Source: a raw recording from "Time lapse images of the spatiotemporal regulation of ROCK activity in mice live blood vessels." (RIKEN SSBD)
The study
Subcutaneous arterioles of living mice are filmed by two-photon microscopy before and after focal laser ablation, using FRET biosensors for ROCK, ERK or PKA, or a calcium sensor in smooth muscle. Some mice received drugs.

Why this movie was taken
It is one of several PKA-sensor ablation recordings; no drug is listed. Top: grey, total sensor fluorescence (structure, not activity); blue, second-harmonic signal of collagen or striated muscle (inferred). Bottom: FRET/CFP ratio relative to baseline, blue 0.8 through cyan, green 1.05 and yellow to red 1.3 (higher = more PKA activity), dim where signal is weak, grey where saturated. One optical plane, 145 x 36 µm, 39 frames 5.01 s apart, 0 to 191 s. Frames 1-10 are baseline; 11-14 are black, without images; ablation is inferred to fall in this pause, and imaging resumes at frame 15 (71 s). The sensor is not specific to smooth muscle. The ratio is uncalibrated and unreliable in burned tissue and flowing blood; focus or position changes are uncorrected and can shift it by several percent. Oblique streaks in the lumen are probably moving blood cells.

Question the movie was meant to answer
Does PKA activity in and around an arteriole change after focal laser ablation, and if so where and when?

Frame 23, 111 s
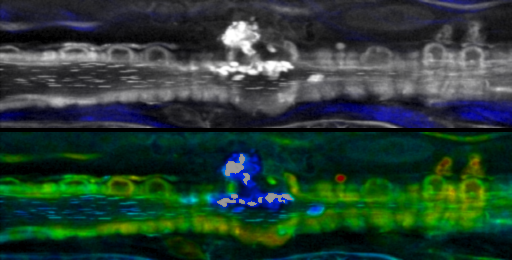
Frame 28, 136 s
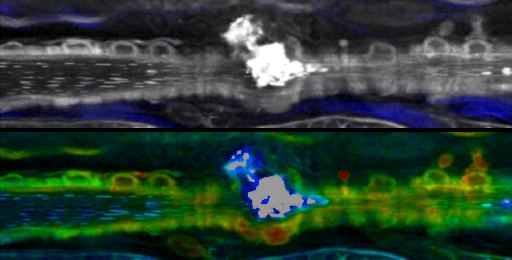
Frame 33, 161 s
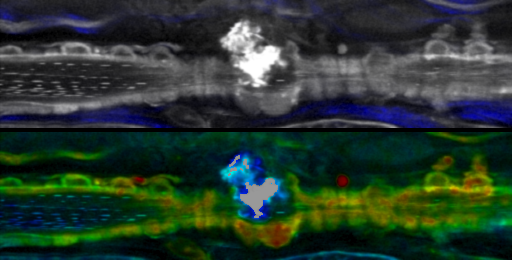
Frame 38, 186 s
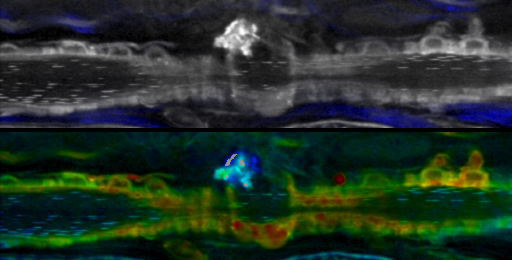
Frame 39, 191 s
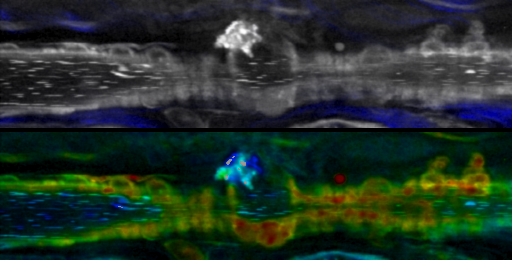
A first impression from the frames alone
A second constriction beside the wound starts as flow and platelet-like material return. Seen: after partly relaxing by 96-101 s, the stretches next to the wound narrow again by 111 s and reach about 10 µm by 161 s, while the wider side farther off keeps opening. The renewed narrowing coincides with returning flow (101-106 s) and the first clumps (111 s). The narrow side opens after the plug clears, but the neck on the wider side persists. Known: activated platelets release thromboxane and serotonin, and restored pressure can evoke myogenic contraction. Inference: this may be a second constriction with a different cause from the first. Narrowing seems to begin about when the clumps appear or just before, so reperfusion pressure or a lasting injury signal competes with the platelet explanation.

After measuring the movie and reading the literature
Artery edge beside wound slowly narrows
In one of four recordings, the edge of a tiny mouse artery just upstream of a laser wound slowly drew inward while the vessel farther upstream widened, but a distinct second constriction triggered by returning blood or clumps is not shown.

The tests that would establish a second constriction, volume imaging and blocking platelets or receptors, cannot be run here. The test that could be run, wall position against nearby tissue, came out mostly against it.

After injury this arteriole closes, reopens and is then partly plugged. The reader proposed that the wall beside the wound relaxes by 96-101 s and constricts again as blood and clumps return. In 1 of 4 movies the upstream edge does end narrower than it looked at 96-101 s: about 13.5 µm, then 10-11 µm from 141 s, while the vessel farther upstream widens from 17.6 to about 19.3 µm.

That is not a clean relax-and-reconstrict sequence. Width swings in pairs of frames, and at 86-91 s the edge was almost as narrow as at the end. The step at 106 s also shrinks the wide lumen and coincides with a lateral jump. Referred to nearby tissue, the lower wall drifts inward from the first images: 30.4 µm at 76 s, 29.5-30.1 at 101 s, 26.7-27.5 at 171 s. The adjacent wide wall moves little. The apparent relaxation lies mainly in the blurred upper edge. Against my reading, the drift is faster after 106 s, and one of two bands shows a small outward blip at 96-101 s. A separate tracking method saw no second narrowing.

A single plane could have produced part of this. Lower-left tissue resembles frame 21 less as time passes, so slow plane change is not excluded, although a large jump at 106 s is not shown.

The two sides differ. The clump leaves rightwards, so the right side is taken as downstream. It reopens within one frame of plug release, which fits passive recovery of pressure. The upstream side does not clearly recover. Continued contraction there is an inference; pressure, calcium and depth were not measured in this movie.

In 0 of 3 other movies does renewed narrowing appear only beside the wound at reflow. 200522_003 and 200626_004 mainly widen; 200706_07 recloses over the whole field without fast flow.

The platelet idea has timing only, and the drift precedes the first large clumps at 111 s. The nearest paper opened, PMC11406265, reports upstream constriction after focal two-photon injury in brain. What remains new is one local two-minute wall course, weakly supported. The source paper was not found.

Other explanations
A. A true separate second contraction of the upstream neck, about 106-160 s (about 15%). For: faster inward drift then, lumen contrast lost from frame 29 and not clearly regained after plug release. Against: lower wall already moving inward earlier, no volume data, 0 of 3 other movies.
B. Platelet mediators specifically (subset of A, about 5%). For: clumps precede the settled narrowing by about 30 s. Against: inward drift starts before clumps; downstream neck reopens at plug release; in 200626_004, with wall deposit and flow, the vessel widens. Needed tests, platelet depletion and receptor block, cannot be run here.
C. Reflow pressure (myogenic) (subset of A, about 5%). For: flow returns at 96-106 s. Against: the wider upstream wall sees that pressure and widens. No pressure or calcium record in this movie.
D. Purely focus or tilt, no diameter change (about 20%). For: single plane, paired swings, falling tissue similarity. Against: wide side keeps a clear lumen while the neck changes, and wall movement is local.
E. Passive pressure drop behind the plug: fits the downstream neck only (1 of 2 necks).

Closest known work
Nearest opened: PMC11406265 (passages). Two-photon laser injury of single brain capillaries gives upstream constriction, prominent at 10 min, with no comparable change downstream. Same: focal two-photon injury, upstream constriction. Differs: capillary target, brain, minutes to weeks, no wall tracking in the first two minutes, no reflow or clump timing. Left as new: only the first-two-minute local wall course in one arteriole, and that is weak.
PMC10942987 (opened, passages): arteriolar smooth muscle after occlusion and reperfusion, constricted, unchanged and dilated vessels; hours, no wound.
PMC7383902 (opened, passages): review of intravital biosensors and cycles of thrombus formation; no neck constriction in the passages returned.
PMC9481242 (opening only): optogenetic arteriole constriction; no injury.
Platelet vasoconstrictors and myogenic tone are established knowledge, not tested here.

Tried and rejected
Per-frame half-maximum and steepest-gradient edges jumped between layers and were dropped. Dynamic programming was stable but followed the inner bright line in early upstream frames; its result contradicts a second narrowing and is reported. My earlier reading that part of the indentation was the wide lower wall moving out is withdrawn: referred to tissue that wall hardly moves. Other-movie automatic widths are noisy; only large lumen changes were used. PKA ratio was not used to infer contraction.
Projection or averaging: frames are single planes, smoothed; axial blur and a plane near the tube's edge can fill a narrow lumen and shorten its chord, so excerpting one plane could produce part of the effect. Averaging across 12-25 px along the vessel cannot produce a shift in time. Fixed contrast cannot move walls, but brightness fading can bias threshold edges.

